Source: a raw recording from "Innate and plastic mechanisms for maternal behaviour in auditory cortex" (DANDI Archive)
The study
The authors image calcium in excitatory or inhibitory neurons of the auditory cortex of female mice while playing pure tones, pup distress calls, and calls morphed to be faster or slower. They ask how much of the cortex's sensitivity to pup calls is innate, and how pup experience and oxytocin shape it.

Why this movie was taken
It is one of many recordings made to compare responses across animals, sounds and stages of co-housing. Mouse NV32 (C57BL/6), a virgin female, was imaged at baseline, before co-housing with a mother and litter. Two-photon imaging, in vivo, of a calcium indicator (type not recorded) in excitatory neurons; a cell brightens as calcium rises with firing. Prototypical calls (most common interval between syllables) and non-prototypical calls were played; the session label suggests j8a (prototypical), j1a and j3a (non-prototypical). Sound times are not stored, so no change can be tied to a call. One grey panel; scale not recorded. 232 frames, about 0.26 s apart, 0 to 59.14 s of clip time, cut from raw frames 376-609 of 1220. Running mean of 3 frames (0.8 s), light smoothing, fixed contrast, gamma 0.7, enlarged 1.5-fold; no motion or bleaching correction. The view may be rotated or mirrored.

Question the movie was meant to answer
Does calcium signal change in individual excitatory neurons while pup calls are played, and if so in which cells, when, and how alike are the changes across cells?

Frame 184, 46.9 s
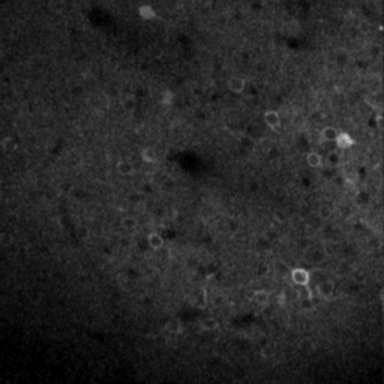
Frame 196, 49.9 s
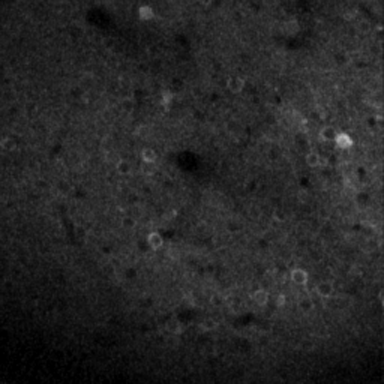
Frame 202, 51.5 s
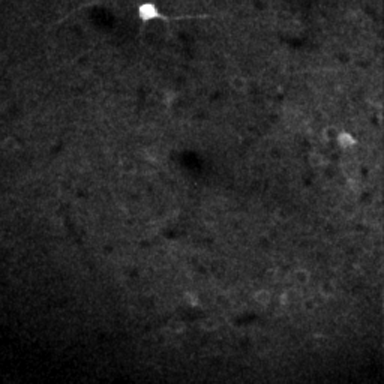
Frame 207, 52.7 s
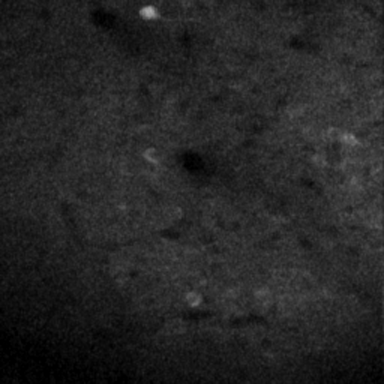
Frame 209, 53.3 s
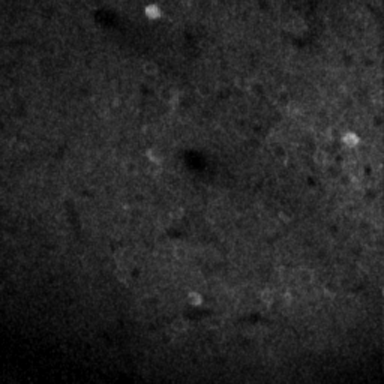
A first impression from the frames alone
Two distant neurons fire together twice, about two seconds apart. The frames show both somata starting from rest near 46.3 s, peaking near 47.4-47.9 s, falling by 48.9 s, and rising together more weakly at 49.4-49.7 s. The ring shapes and dark nuclei hold in still tissue. Shared repetition argues for common input or membership of one ensemble. The weaker second response resembles adaptation to a repeated stimulus, but this is inference because no sound times are stored. Most neighbours did not repeat.

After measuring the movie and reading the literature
Two cells flash twice within a brief burst
In one mouse, two otherwise quiet hearing-cortex cells lit up together twice within about three seconds; other structures lit at the same moment the first time, and nothing recorded says whether a sound caused it.

What caused the event could not be tested: sound times, behaviour and four fifths of the recording are missing. What can be tested is whether it happened and who took part.

Two ring-shaped pyramidal somata, about 150 pixels apart, sit dark for 46 s and then brighten together. They more than double (dF/F 2.40 and 2.54, noise near 0.04), sag, and rise again to 0.93 and 1.27. Both first cross threshold in the same displayed frame, 182, and not before. Undoing the three-frame mean places their second jump about 2.8 s later, again together. The tissue was nearly still and a bright static soma stayed level. The averaging cannot make two peaks eight frames apart. The reader's observation stands.

They were not alone. In the same frame a third soma, a dendrite-like streak and a bright spot at the edge also rise: five structures, three of them somata. The streak may belong to a cell already counted. Tested against matched windows, the first surge exceeds 71 of 71 shams, and the background brightens about 7% with it. I therefore read the first surge as a short, sparse population burst. My earlier sham test was unmatched; done properly, the second surge is not reliably wider than usual activity. It is secure for the two cells and the edge spot, with one newcomer.

Several measurements count against a lasting partnership. The pair's correlation of 0.90 falls to 0.02 outside the episode. In a sibling recording of the same field neither cell passes threshold in 59 s, though a weak, subthreshold rise at frame 156 is possible, and the edge spot fires there without them. The reader's 'shared input' is plausible but inferred; 'one ensemble' rests on one episode. 'Adaptation' is weak: the second rise rides on undecayed calcium, members change, and call spacing is unknown. Movement follows within about two seconds, but two other movement bouts bring no firing in the pair.

Distant sources sharing two peaks exceed a shift null in 4 of 5 other movies, including pure tones, and not in rec_15980926. That test is uncorrected and cannot separate neurites from cells, so it shows only that nothing here is peculiar to pup calls.

The source paper could not be opened; the abstract concerns tuning to call interval. The nearest paper opened, PMC6737089, already describes variable co-active ensembles in awake mouse A1. What remains is one clear instance. The full recording with call times would decide whether sound drove it.

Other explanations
1. A dedicated A-B ensemble or private link. For: two matching peaks, r=0.90. Against: other structures share the first onset, K shares both peaks, correlation is 0.02 outside the episode. About 12%.
2. Two presentations of one call with adaptation (a special case of the call account). For: smaller second peak. Against: summation on undecayed calcium, changing members, unknown call spacing. About 12%.
3. Selectivity for a non-prototypical call. For: silence when only prototypical calls were played. Against: one episode; the sibling is a separate minute, so rare firing explains it equally well. About 6%.
4. Movement or arousal. For: a motion bout at frames 203-217 follows within about 1-2 s of the end of the episode. Against: neither of the other two bouts over 2 px (6-11, 47-64) comes with A/B firing. About 20%.
5. Motion, focus, splice, neuropil or the 3-frame mean. Under 2%.
6. Chance overlap of independent cells. The strict two-peak count gives only p=0.045 over the whole movie, uncorrected; the shared first onset argues against it. About 4%.
Rivals 2 and 3 overlap with each other, and 1 is compatible with 2-4, so these figures do not sum to 100.

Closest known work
Nearest opened: PMC6737089, two-photon imaging of mouse A1 pyramidal cells. Same: sparse cells co-fire in variable ensembles during ongoing and sound-evoked activity, with heavy-tailed pair correlations read as shared input or interaction over distance. Differs: tones, 30 Hz. Left as new: only this instance, a two-surge burst in a pup-naive female during pup-call playback; no new principle.
PMC12685297 (opened): the same sound recruits different A1 ensembles on each repeat; differs in tones and optogenetics.
PMC8376248 (opened): co-active ensembles in visual cortex, spontaneous and evoked; differs in area and timescale.
PMC4697675 (opened): meeting abstract on few discrete states in local auditory cortex; model.
PMC8387235 (opened): auditory-cortex responses to pup-call playback by single units and photometry; no two-photon pairs.
PMC2214813, PMC5830453 (openings only): sparse sound responses.

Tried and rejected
Call times from background periodicity: autocorrelation at most 0.2 in this movie, not usable. First sham count (0.12 blobs) withdrawn: the shams shared frames with the noise estimate and the second event used a shorter window; the matched rerun supports the first surge only. Firing of the pair elsewhere: none; the method does find other cells there. B's sibling maximum is 3.9 noise units at frame 156, just under threshold, with A at 2.3; sibling r(A,B)=0.19 sits at the edge of its null (-0.21 to 0.18), so weak co-activity is not excluded. rec_15980857 did not match the field.
Processing: the 3-frame mean spreads each onset by one frame and smooths the dip, so it cannot create two peaks 8-9 frames apart; it could blur lags of one frame. Fixed contrast and gamma were inverted. Excerpting matters: 234 of 1220 raw frames were seen, so 'otherwise silent' holds only for this clip.

